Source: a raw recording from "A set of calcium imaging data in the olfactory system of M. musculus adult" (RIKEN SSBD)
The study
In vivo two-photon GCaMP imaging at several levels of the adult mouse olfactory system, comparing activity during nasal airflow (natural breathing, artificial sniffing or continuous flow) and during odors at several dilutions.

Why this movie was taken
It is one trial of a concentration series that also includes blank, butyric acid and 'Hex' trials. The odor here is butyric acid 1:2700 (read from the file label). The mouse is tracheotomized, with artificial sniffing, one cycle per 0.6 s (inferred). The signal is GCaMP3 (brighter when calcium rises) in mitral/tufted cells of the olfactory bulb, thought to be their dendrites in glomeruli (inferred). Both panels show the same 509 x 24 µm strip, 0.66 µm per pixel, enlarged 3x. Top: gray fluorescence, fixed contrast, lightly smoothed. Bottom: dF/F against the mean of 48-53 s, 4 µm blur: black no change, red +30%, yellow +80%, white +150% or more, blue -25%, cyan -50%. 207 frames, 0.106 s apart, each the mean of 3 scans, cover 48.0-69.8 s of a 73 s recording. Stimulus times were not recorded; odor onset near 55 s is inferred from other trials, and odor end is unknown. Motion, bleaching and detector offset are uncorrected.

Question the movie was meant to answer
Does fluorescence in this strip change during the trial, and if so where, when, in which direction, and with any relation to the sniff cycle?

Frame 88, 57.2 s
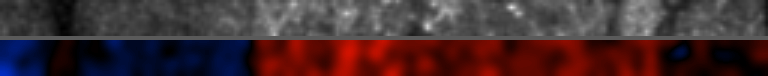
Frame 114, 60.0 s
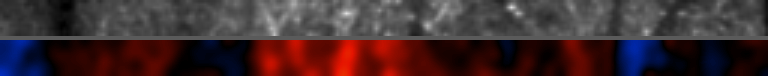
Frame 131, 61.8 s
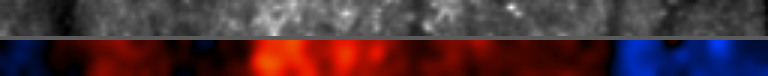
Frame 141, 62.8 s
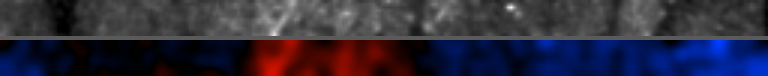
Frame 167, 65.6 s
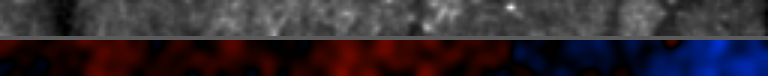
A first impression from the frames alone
Strongly odor-driven glomeruli sink below rest and lose their airflow ripple while neighbouring glomeruli keep theirs. Seen: both areas go about 10-18% below rest after the odor peak. The patch has only a faint ripple until about 64 s, and its neighbour lies flat from about 61.8 s to 66 s. The large unit beside them keeps cycling every 0.6 s, so the sniff itself has not stopped. Known: odor and mechanical responses of sensory neurons share the cAMP cascade. Inference: a strong odor volley may cross-adapt the airflow response of that receptor channel, so airflow-paced input is erased only where odor drove hardest. Presynaptic or periglomerular inhibition could give the same picture. An undershoot below the sniff-paced mean also suggests that part of the resting signal is itself airflow-driven.

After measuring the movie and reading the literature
Odor leaves two bulb areas briefly sniff-blind
In all three butyric acid trials from one mouse, two neighbouring olfactory-bulb areas that the odor had strongly driven fell below rest and largely stopped following the artificial sniffs for a few seconds, while the adjoining area kept following them; three other areas driven as strongly did not go silent in this way.

What is missing comes first. No sensory-axon signal, inhibition block or odor-free airflow line is available, so neither the site nor the nature of the lost input was tested. The data are one mouse, one strip and one trial per condition.

What is seen: mitral/tufted dendrites in this strip pulse with each 0.6 s artificial sniff before any odor. After a butyric acid burst, the far-right neuropil (H) fell to -13% and its ripple from 4.9% to 0.1%, the noise floor, at 61.9-63.9 s. The compact patch (G) fell similarly; its ripple dropped from 6.2% to 1-2% without vanishing. The adjoining large unit (E) stayed at 5.7-6.2%. Averaging three scans per frame treats E and H alike, no pixels were near black, and the coloured panel agrees, so projection, clipping or focus is very unlikely.

Both areas undershot in 3 of 3 butyric acid trials and not in the blank or 'Hex' trial. H was near-flat in 2 of 3; at the highest dose 3.2% remained. H becomes fully flat only when the odor apparently ends, near 61.7 s; before that it carries a phase-shifted ripple.

The general rule fails. Of 10 strongly driven unit-trials, 6 undershot at 61.9-63.9 s and 4 also had ripple below the whole no-odor range; the 6 come from 2 of 5 units. None of 18 weakly driven unit-trials did either. So after odor, silence occurred only after strong drive, but strong drive did not ensure it. During odor, 4 of 18 weakly driven unit-trials also lost ripple, so excitation is not required for ripple loss.

The likeliest cause (about 50%) is adaptation or silencing of the sensory neurons feeding G and H. Borders, odor dependence and the undershoot's size fit: losing sniff drive should lower fluorescence 8-16% under assumed decay times (inference). Late-odor ripple in H rises with concentration, 3.0, 5.5 and 12.0%, but the blank gives 7.5%, which weakens that argument. Local or receptor-level inhibition (30%) is a serious rival. The lost ripple may be trace odor rather than airflow: H responds in the blank and rebounds to 13-14% late in two trials.

The nearest paper opened, PMC4585128, places glomerular odor habituation in the periphery; PMC8059884 links suppressed mitral/tufted calcium to reduced glutamate input. What may be new is only the seconds-long loss of resting sniff ripple in these two units. The source paper could not be read, and its Figure 6/S6 may already show it. I call this a new case of a known kind.

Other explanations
1. Glomerular inhibition (periglomerular/short-axon, presynaptic GABA-B/D2, self-inhibition) or receptor-level odor inhibition: about 30%. For: 4 of 18 weakly driven unit-trials lost ripple during odor, 3 of those 4 with means below the no-odor range (-2.3 to -9.8%). Against, for G/H: 0 of 18 weakly driven unit-trials are silent at 61.9-65.9 s, when H is, and E next door is spared. Postsynaptic or presynaptic inhibition restricted to G and H remains possible.

2. Depolarization block of sensory neurons rather than transduction adaptation: about 15%, inseparable here.

3. Identity of the lost input (compatible with all the above): trace butyric acid rather than mechanical airflow, about 45%. For: the blank gives H +18 to +22% and 10-11% ripple at 56-59.8 s, suggesting great sensitivity to contamination or to a valve-flow change; H ripple rebounds to 13-14% at 67.9-69.8 s after Bua2700/Bua8100. Against: units with little butyric acid response also have resting ripple.

4. Motion, focus, bleaching, clipping, projection or averaging: under 3%. Each frame averages 3 scans over 0.106 s, about 5.6 frames per sniff, identical before and after and for E; ROI averaging could hide opposing phases, but every 4-column bin of H is flat in Bua2700. The dF/F baseline cannot change ripple, and its choice affects the size of the undershoot only slightly.

5. Airflow stopped: contradicted by E.

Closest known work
Nearest opened: PMC4585128 (find passages), Ogg et al. 2015. GCaMP2 glomerular odor responses habituate after 30 s of odor, also across structurally similar odorants; nerve stimulation still works, so the site is peripheral. Same: odor-induced loss of glomerular drive. Differs: later odor pulses, minutes-long recovery. Left as possibly new: loss of the no-odor sniff ripple, with undershoot, for seconds after odor in 2 of 5 strongly driven units.

PMC8059884 (opened, find passages): more adaptation at higher concentration; mitral/tufted calcium suppression nearly always comes with lower glutamate, read as lost drive. Same: suppression and adaptation of inputs. Differs: no post-odor loss of airflow pacing in the passages read.

Lecoq et al. 2009, PMC6666444 (not openable; cited): peripheral adaptation at high concentration; perhaps the closest mechanism. Whether it covers resting ripple is unknown.

PMC13116878 (opened, passages): basal glomerular activity is partly airflow-driven and falls with nostril plugging. Same: airflow contributes to rest. Differs: no odor-airflow cross-adaptation in the passages read.

PMC7335155 (opened, passages): receptor-level antagonism between odors; relevant to inhibition during odor only.

Iwata et al. 2017 (not available): probable source.

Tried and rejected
- 'Erased only where odor drove hardest': rejected as a rule (after odor 6 of 10 strongly driven unit-trials undershoot, 4 of 10 with ripple below the no-odor range; during odor 4 of 18 weakly driven unit-trials lose ripple).
- More odor, more loss: not supported. H keeps 3.2% in Bua300, against 0.1% and 0.5% in Bua2700 and Bua8100.
- Clipping or colour decoding as the cause of flatness: tested and rejected.
- Dose ordering of late-odor H ripple as proof of shifted sensitivity: downgraded, because the blank has 7.5%.
- G as a clean unit: its ripple is reduced but not abolished, phase-shifted, and may include E signal; H is the stronger case.
- My earlier wording that A/B regain ripple by about 60-61 s: A in Bua8100 returns to its median only at 65.1 s, though it is within its no-odor range by 59.6-61.6 s.
- Decay constant: assumed 0.3-0.6 s, not fitted.

